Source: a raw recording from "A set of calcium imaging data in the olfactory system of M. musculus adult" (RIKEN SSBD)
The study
The authors use in vivo two-photon calcium imaging at several levels of the adult mouse olfactory system, from sensory neurons to mitral/tufted cells, to compare activity during nasal airflow and during odors at several dilutions.

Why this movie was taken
It is one recording of many, not chosen for its content. The mouse is tracheotomized, with artificial sniffing at one cycle per 0.6 s (inferred). GCaMP3 (brighter when calcium rises) reports mitral/tufted cells, probably their dendrites in glomeruli. The odor is octylamine 1:100 (inferred from the file label), for 12 s. Stimulus times were not recorded; onset at about 55 s is inferred, so the end would be about 67 s. Both panels show the same 262 x 24 µm strip, 0.66 µm per pixel. Top: fluorescence, lightly smoothed. Bottom: dF/F against the 48-53 s mean, 4 µm blur; black no change, red to yellow to white increase, blue to cyan decrease. There are 310 frames 0.090 s apart, each the mean of 3 scans, covering 48.0-75.9 s of an 81 s recording. Motion, bleaching and detector offset are uncorrected, so movement or drift can mimic signal changes. No structures are labelled.

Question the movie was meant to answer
Does fluorescence in this strip change around the odor exposure or with the sniff cycle, and if so where and when?

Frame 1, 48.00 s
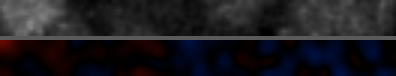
Mitral and tufted cells, the output neurons of the olfactory bulb, carry the GCaMP3 here. Each sends a primary dendrite into a glomerulus, where it branches into a tuft and receives glutamate from sensory axons that all express the same odorant receptor. Periglomerular and short-axon cells shape that input by inhibition, so an odor can excite one glomerulus and suppress its neighbour. Sensory neurons in other preparations also respond to airflow pressure itself, so the artificial sniff, one per 0.6 s, may pace these dendrites without any odor. Octylamine, an amine, will test whether its inferred arrival near 55 s adds to or overrides that airflow drive.

The tissue is now in its pre-odor baseline. The brightest patch, about 40 µm wide at one end of the strip, and the dimmer patches beyond a dark stretch are probably parts of dendritic tufts in different glomeruli, with less labelled neuropil between; resting brightness reflects indicator amount as much as calcium. Calcium sits close to its 48-53 s mean, with only weak, patchy deviations: slight increases toward the bright end, slight decreases toward the other. These could be sniff-related activity, noise or small tissue movement, and one frame cannot separate them.

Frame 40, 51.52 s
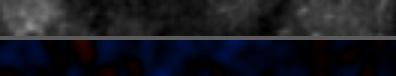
The mitral/tufted dendrites are not silent before the odor: those in the brightest patch and in the dimmer middle stretch raise their calcium signal together about once per 0.6 s. The brightest patch peaks near 48.7, 49.3, 50.5 and 51.2 s, at most about 14% above its mean, with a weak cycle near 49.9 s and dips of up to about 9% between. The middle stretch pulses at the same times. At 51.52 s both are simply between pulses. The patch at the opposite end barely follows; it only wanders slowly within about 4% of its mean.

Sensory neurons respond to moving air partly as pressure sensors, and bulb cells lock to the sniff without odor [PMC7378796], so the artificial sniff probably drives these tufts directly. Receptor types differ in airflow sensitivity [PMC13116878], which could leave the far glomerulus nearly unpaced. Its steadiness argues against a uniform brightness change, and the bright spots inside the brightest patch hold position through the cycle. Any odor response must exceed this airflow rhythm and persist.

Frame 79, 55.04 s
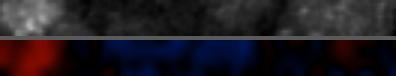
The tuft dendrites in the brightest patch may be starting an extra calcium rise, but its size alone does not yet prove it. Their airflow pulses continue at 51.70, 52.33, 53.51, 54.23 and 54.77 s on a slightly sinking level. The signal is then near its mean at 54.95 s and about 12% above it at 55.04 s, so the step took about 0.09 s. It exceeds the latest pulses but not the largest resting one, near 48.7 s.

The timing is stranger than the size. The middle stretch, which normally pulses with the brightest patch, is at its trough, so this patch is rising when airflow alone should leave it low. A shared rise filling one patch fits one glomerulus's sensory axons releasing glutamate onto its tufts, probably letting calcium in through NMDA receptors and voltage-gated channels. The moment matches the inferred octylamine onset, but that time was not recorded and one moment cannot show persistence. The middle dip belongs to its airflow rhythm and is not evidence of lateral inhibition; the far patch has not moved beyond its resting range.

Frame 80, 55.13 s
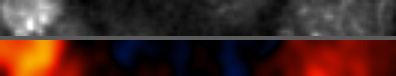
The mitral/tufted dendrites in the brightest patch are now taking up calcium steeply, climbing from about 12% to about 50% above their mean in 0.09 s, far beyond any airflow pulse. The dendrites at the opposite end have joined within the same 0.09 s, with a smaller but broad increase of about 17%, well above their resting range of about 4%. A small dim area beside the brightest patch has begun to rise too.

Both patches probably receive the same inhaled pulse, through sensory axons carrying different receptors if they are separate glomeruli. Stronger or earlier sensory input would give the brightest patch its lead. The far dendrites hardly followed the airflow before, so their rise points to odor rather than a larger sniff. The middle stretch is still near its sniff trough, which argues against a uniform brightness change, and bright spots inside both patches hold position. A focus shift is less likely but not excluded. Whether the rise outlasts one sniff is untested.

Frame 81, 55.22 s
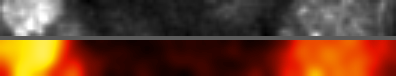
The dendrites of the far patch now take up calcium steeply, reaching in 0.09 s roughly the relative rise the brightest patch had one frame earlier, while the brightest patch keeps climbing. The two probably respond to the same inhalation about a tenth of a second apart. Differences in receptor sensitivity or input strength could produce that lag; inhalation-linked glutamate onset varies between glomeruli by a similar amount in other work [PMC8059884]. The uncorrected detector offset makes their dF/F amplitudes unsafe to compare.

The far patch brightens across most of its width and its rise fades near its resting border, as expected if tufts in one glomerulus share sensory input. The small dim area beside the brightest patch roughly doubles its rise, perhaps dendrites at its edge or a neighbouring tuft.

The middle stretch leaves its trough and sits about 5% above its mean, no more than its usual airflow pulse, so nothing suggests inhibition there. Bright spots stay in place, again favouring calcium over sideways movement. GCaMP3 probably lags the true calcium rise.

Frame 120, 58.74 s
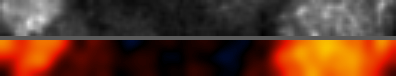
The mitral/tufted dendrites in both patches answer each sniff with a calcium pulse riding on a large odor-raised level, and that level is already falling. The brightest patch peaks at 55.95 s, then at 56.49, 57.12, 57.66 and 58.38 s, each peak lower; its lows near 56.2, 56.9, 57.4, 58.0 and 58.7 s are troughs between sniffs. The far patch peaks 0.1-0.3 s after each, highest at 56.13 s, and also weakens steadily rather than holding. Averaged over a sniff, by 58.74 s the brightest patch has lost more than half of its rise and the far patch about two fifths. The dim area beside the brightest patch falls faster still.

Each inhalation probably renews sensory glutamate release, so the responses outlast many sniffs. The decline spans several sniffs, too slow for GCaMP3 decay alone. Sensory neuron adaptation is a likely cause: peripheral adaptation explains most glomerular habituation to a 30 s odor in other work [PMC4585128]. Periglomerular inhibition of axon terminals could add to it. The far tufts, which scarcely followed airflow, now pulse strongly, so odor has brought them under sniff control.

The middle rises about 10% at first, perhaps scattered light or weak neuropil activity, then returns to baseline.

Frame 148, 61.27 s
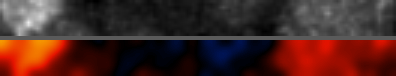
The two groups of mitral/tufted dendrites keep pulsing once per sniff, slightly out of step, while the calcium level under both sinks. The brightest patch peaks at 59.02, 59.56, 60.19 and 60.73 s and is rising again at 61.27 s. The far patch peaks at 59.20, 59.74, 60.37 and 61.00 s, about 0.2 s later each time, and reaches its lowest trough so far at 61.27 s. Because the lag is about a third of the cycle, one patch is often high as the other falls, and they look as if they alternate.

Different delays of sensory input or local inhibition could set that order. The far patch declines more over this stretch, as expected if adaptation or growing inhibition trims each inhalation's glutamate release while odor is presumably still present. Rhythmic focus tilt is a weaker explanation, because the same sniff barely moved the far patch's signal before the odor.

The middle still pulses in step with the brightest patch, but weakly, and its part nearest the far patch is sliding below its pre-odor mean. Reduced airflow drive, weak inhibition or slow drift could do this.

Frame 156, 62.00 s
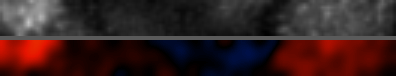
The mitral/tufted dendrites show one clear calcium pulse in each patch, with the far patch following the brightest. The brightest patch peaks near 61.36 s, just as the far patch begins to climb; the far patch peaks near 61.55 s, while the first is already falling. The lag is therefore about 0.2 s, a third of the sniff. The brightest patch then stops falling and stays about 20% above its mean from 61.7 to 62.00 s, when its next pulse is due, so that pulse appears only as a shoulder. The far patch sinks to about 13% by 62.00 s.

Each inhalation probably renews sensory glutamate release while leftover calcium and GCaMP3's decay hold up the troughs. The same patch led at odor onset, so different input latencies could set this order. The bright spots inside each patch keep the same arrangement between highs and lows and scarcely shift, which favours calcium over rhythmic movement. The middle decrease broadens, then shrinks, and remains too weak to establish inhibition.

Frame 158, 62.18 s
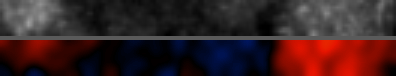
The mitral/tufted dendrites repeat the same order on the next cycle: the brightest patch falls while the far patch takes up calcium. The brightest patch ends its shoulder at 62.00 s and keeps only a weak elevation by 62.18 s. The far patch climbs across most of its width, reaching its highest level here at 62.18 s, about 0.64 s after its last peak. The far one again follows, as expected from inhalation-timed glutamate release with different input delays.

The fall takes about 0.2 s, which GCaMP3 can follow: its signal decays in roughly that time in beating heart cells [PMC4630588]. One edge of the brightest patch drops below its pre-odor mean because it has carried less signal than the rest of the patch for seconds. It rises and falls in step with the whole patch, and a slow sideways drift of about half a micrometre accounts for part of its deficit. Spots stand out more in whichever patch is brighter, as a shared calcium rise would make them, so they do not show a focus tilt. The weak middle decrease spreads toward the brightest patch and does not establish inhibition.

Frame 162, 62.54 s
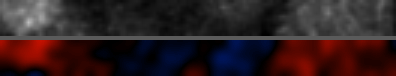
The mitral/tufted dendrites in the two patches exchange states again: the far patch loses most of its calcium signal while the brightest patch pulses. The far patch holds its peak through 62.27 s, then fades across most of its width to weak elevation by 62.54 s. The brightest patch bottoms at 62.27 s and climbs steadily to 62.54 s.

The brightest patch thus leads another cycle, as expected if each inhalation renews glutamate release and sensory input reaches the far glomerulus later. The far signal halves within about 0.3 s, which GCaMP3 can follow if calcium itself is cleared quickly between inhalations. The low edge of the brightest patch dips deepest at the patch's trough and recovers with it, so it shares the pulse. The middle decrease also broadens around 62.27-62.36 s, then breaks up. The middle still pulses weakly in step with the brightest patch, so this is the trough of its own airflow rhythm rather than inhibition timed by the far patch.

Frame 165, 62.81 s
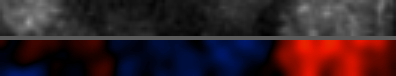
The mitral/tufted dendrites complete another handover: the brightest patch loses calcium signal while the far patch, nearly flat until 62.63 s, rises steeply by 62.81 s. The brightest patch peaks at 62.54 s and falls in every later frame, back to its pre-odor mean. The far patch now follows by nearly 0.3 s, longer than the 0.2 s seen a second earlier, as delayed glutamate release on each inhalation would produce.

The growing lag suggests that the far glomerulus's drive arrives later within the sniff as odor exposure continues. Adapting receptor neurons need more odor to reach threshold, and earlier inhibition could trim the start of each pulse; the movie does not separate these. Focus tilt explains it poorly, because a movement locked to the pump should keep its phase, and the far patch barely changed with the sniff before odor. The middle decrease persists through the handover and still does not establish inhibition.

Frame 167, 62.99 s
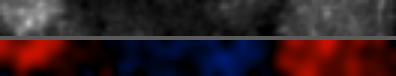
The mitral/tufted dendrites in the brightest patch start another calcium pulse while those in the far patch are only partway through losing theirs. The brightest patch stays near its pre-odor level through 62.90 s, then rises across most of its width by 62.99 s, about 0.45 s after its last peak. A fresh burst of sensory glutamate, probably from the next inhalation, could produce so abrupt a start. The far patch eases gradually from 62.81 s and remains raised.

The two changes are therefore not mirror images: one patch jumps within 0.09 s while the other declines slowly, so both are briefly elevated. A focus seesaw explains this less well, and a quick rise beside a slower fall suits GCaMP3 better. The low edge of the brightest patch recovers along with the rise and its spots stand out more, as expected when calcium lifts the whole tuft. The middle decrease shrinks toward the brightest patch but persists near the far one, still too weak to establish inhibition.

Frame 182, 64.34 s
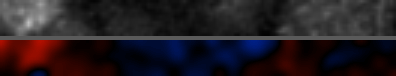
The mitral/tufted dendrites keep pulsing with the sniff, but on a falling calcium level. The brightest patch is high at 63.17 and 63.71 s and partly up again at 64.34 s; the far patch is high at 63.44 and 64.07 s, so each repeats at roughly 0.6 s. Each high is weaker than the one before, and by 64.34 s the far patch has sunk to about its pre-odor level, dipping below it in places. With odor presumably still on, receptor adaptation or presynaptic inhibition by periglomerular cells could be shrinking each inhalation's glutamate release. Bleaching or slow drift would also lower both.

The far patch now trails by about 0.3 s, half a sniff, so the patches oppose each other at most moments and look similar only in passing at 63.89 s. A far patch near its resting brightness still pulses far more than it did at rest with the same airflow, so odor drive is the better explanation than sniff-locked movement. The middle decrease now persists through whole cycles, and its own airflow pulse is weaker than before odor; reduced airflow drive, inhibition or drift could cause this.

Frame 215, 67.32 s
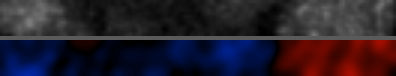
The mitral/tufted dendrites change behaviour near the inferred odor end: the brightest patch misses its next sniff pulse and slides below its pre-odor mean, while the far patch starts to climb. Until then both kept pulsing on an almost exhausted odor level. The brightest patch peaks at 64.89, 65.43, 66.15 and 66.69 s, mostly 14-21% above its mean with troughs near baseline. The far patch peaks about half a sniff later each time and shrinks, down to only about 4% at 66.33 s. After 66.69 s the brightest patch falls without recovering, although another peak was due by about 67.3 s. The far patch turns up from its low at 66.78 s and is 12% above its mean at 67.32 s.

If octylamine has just stopped, the first glomerulus's tufts have lost more than the added odor drive, because they also drop the airflow pulses they had at rest. Adapted sensory axons or inhibition of their terminals could do this. The far tufts may be released from inhibition or receive new input.

The middle decrease is now deepest, near 67.1 s, and its airflow pulses are small. It continues whichever patch is high, so weakened airflow drive, inhibition or drift remain possible.

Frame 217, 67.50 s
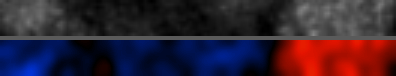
The mitral/tufted dendrites of the far patch take up calcium steadily, in similar steps over 0.18 s, reaching about 24% above their pre-odor mean, more than twice any of their pulses of the last two and a half seconds. The rise covers almost the whole patch and stops at its resting border, as a shared burst of sensory glutamate into one glomerulus would produce. It began before this interval and now continues upward through the time when a sniff pulse of the recent size would have ended, so it is probably more than another pulse. Coming at or just after the inferred odor end, it could be an off-response, a change in how airflow drives these sensory neurons, or lingering octylamine.

The brightest patch sinks a little further as the far one climbs, from 7% to 11% below its mean, so the two are not equal mirror images. Three other exposures of this strip show the same pairing of rise and fall at this time, which argues against chance focus drift. The middle decrease barely responds, which leaves its cause open.

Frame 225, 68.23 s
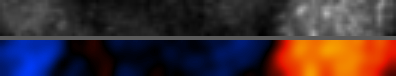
The mitral/tufted dendrites of the two patches stop alternating: the far patch holds its calcium up for longer than one sniff and climbs to about 50% above its pre-odor mean, while the brightest patch sinks to about 18% below its own. The far patch gains most by 67.60 s, nearly levels off to 67.96 s, then climbs again to 68.23 s. Sniff pulses now appear only as steps on its rising level.

Coming just after the inferred odor end, a sustained rise fits an off-response, perhaps as inhibition lifts from far-patch tufts or their sensory axons. Lingering octylamine alone would not explain why the signal grows again after fading to baseline, unless a falling concentration relieves some block or adaptation. In the brightest patch the airflow rhythm has almost vanished, so its low level probably reflects lost sensory drive or strong inhibition rather than bleaching. Mitral/tufted suppression usually accompanies reduced glutamate input in other work [PMC8059884]. The same divergence follows three other exposures, so random focus drift is unlikely.

The middle decrease lifts at 67.96 s and partly returns, a sniff pulse on a recovering level. Bleaching alone cannot recover like this.

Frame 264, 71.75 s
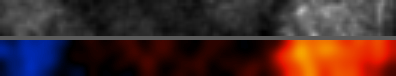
The mitral/tufted dendrites of the far patch keep their calcium signal raised more than four seconds past the inferred odor end, well beyond GCaMP3's own decay. It is highest at 68.86 s, about 65% above the pre-odor mean, and then eases slowly to about 45% at 71.75 s. Sniff pulses ride on it, with peaks at 69.49, 70.12, 70.76 and 71.30 s, although the same airflow hardly moved this patch before odor. The patch that was brightest at rest stays below its mean, though slightly less so by the end, and its own sniff pulses are nearly gone.

The two glomeruli have thus swapped roles: the far tufts now follow the sniff and the other tufts do not. Continued input to the far tufts, from lingering octylamine, a long off-response or heightened airflow sensitivity, could sustain this, while adaptation or inhibition silences the other. The same time course follows three other exposures, so an accidental focus shift is unlikely.

The middle decrease fades gradually, persisting longest near the far patch, and ends faintly above baseline with its sniff pulses stronger again. Bleaching alone cannot reverse like this; returning airflow drive or lifting inhibition could.

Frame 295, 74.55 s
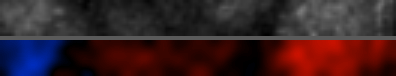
The mitral/tufted dendrites of the far patch are losing their long post-odor calcium elevation while still pulsing with every sniff. Their signal peaks at 71.84, 72.47, 73.10, 73.65 and 74.37 s and dips at 72.20, 72.83, 73.46, 74.01 and 74.55 s, so the uneven samples are sniff phases. The peaks slip from about 46% to 35% above the pre-odor mean and the troughs from about 31% to 19%, so the falling level is real. Fading glutamate release as octylamine clears, or an off-response ending, could explain this.

The patch brightest at rest stays about 10-17% below its mean with hardly any sniff pulse, and shows no steady recovery. Bleaching could lower its level but should not abolish its rhythm, so reduced sensory drive or inhibition is more likely. The spots in the far patch soften only as its signal falls. The middle is faintly raised and pulses once per sniff, nearly as strongly as before the odor, so airflow still reaches the epithelium and no sustained inhibition remains there.

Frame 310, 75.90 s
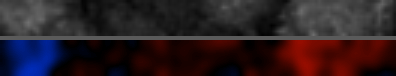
The mitral/tufted dendrites of the far patch still pulse with the sniff, while their calcium level sinks toward its pre-odor mean. Their signal peaks near 75.00 s and more weakly near 75.54 s, with troughs near 74.6, 75.2 and 75.9 s, each lower than the last. The deepening troughs support a fading elevation, about nine seconds after the inferred odor end. Airflow or residual octylamine could time glutamate release as sustained drive wanes.

The patch brightest at rest stays about 10% below its mean with little pulsing, so its airflow drive has not returned. The middle keeps pulsing near or slightly above its baseline. The order of events now reads as an odor response in both patches, a decline under continuing odor, and an aftermath that differs between them. The same sequence follows three other exposures of this strip. It is therefore a reproducible response of these glomeruli, though its cellular cause is not visible here.

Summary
Mitral/tufted dendrites probably receive glutamate from odorant-receptor-specific sensory axons in each glomerulus, while local interneurons adjust that input and sniffing times it. GCaMP3 reports the resulting calcium. Before odor, the patch brightest at rest and the middle stretch pulsed together once per 0.6 s, while the far patch showed no clear rhythm. At 55.04-55.13 s the brightest patch raised its calcium abruptly and the far patch followed by about 0.1 s. Both peaked near 56 s and then declined, pulsing with each sniff, until little elevation was left by about 66 s. Sensory adaptation or presynaptic inhibition could explain that decline. The far patch's lag within the sniff grew from about 0.2 to 0.3 s. Near 67 s, the inferred odor end, the brightest patch fell below its pre-odor mean and nearly stopped pulsing. The far patch climbed again, peaked near 68.9 s and faded with sniff pulses until 75.90 s. The middle sank slightly below baseline during odor and recovered afterwards.

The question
Yes, fluorescence changes both with the odor and with the sniff. The joint rise at 55.04-55.22 s dwarfs the resting rhythm, lasts many sniffs and recurs in three other exposures of this strip, each time at the same phase of the sniff. An octylamine response is the likeliest reading, although stimulus times were not recorded. A 0.6 s rhythm is present before odor in the brightest patch and middle, in both patches during odor, and afterwards mainly in the far patch and middle. Movement is a poor explanation: spot patterns stay nearly constant through the cycle, and the far patch barely follows the same airflow before odor. Slow drift of about half a micrometre occurs but cannot produce these changes. The divergence after 67 s also recurs in every exposure, so it is a repeatable response near odor offset; its mechanism is unknown.

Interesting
1. The far patch lags by about 0.1 s at onset, 0.2 s early in the odor and 0.3 s late in it, and the lag grows in all four exposures. Adaptation could delay when each inhalation reaches threshold, or early inhibition could trim each pulse. Sure of the timing, unsure of the cause. Test with recorded sniff phase, several dilutions and glutamate imaging on the same tufts.

2. After odor the glomeruli swap roles: the far patch stays raised and follows the sniff, while the other sits below baseline and almost loses its airflow rhythm. Lingering odor, an off-response, adaptation or unequal inhibition could contribute. The divergence is secure, the cause uncertain. Test with a measured odor trace, varied durations, blank-air trials and sensory-axon imaging.

3. The middle stretch sinks below baseline during late odor while its airflow pulses shrink to less than half, then both recover after about 68 s. Bleaching cannot reverse, and the repeats match, so weakened airflow input or lateral inhibition is plausible. Other work found little evidence that lateral inhibition suppresses these cells without reduced glutamate input [PMC8059884]. Moderate confidence in the event, low in the cause. Test by blocking GABA receptors locally while imaging glutamate.

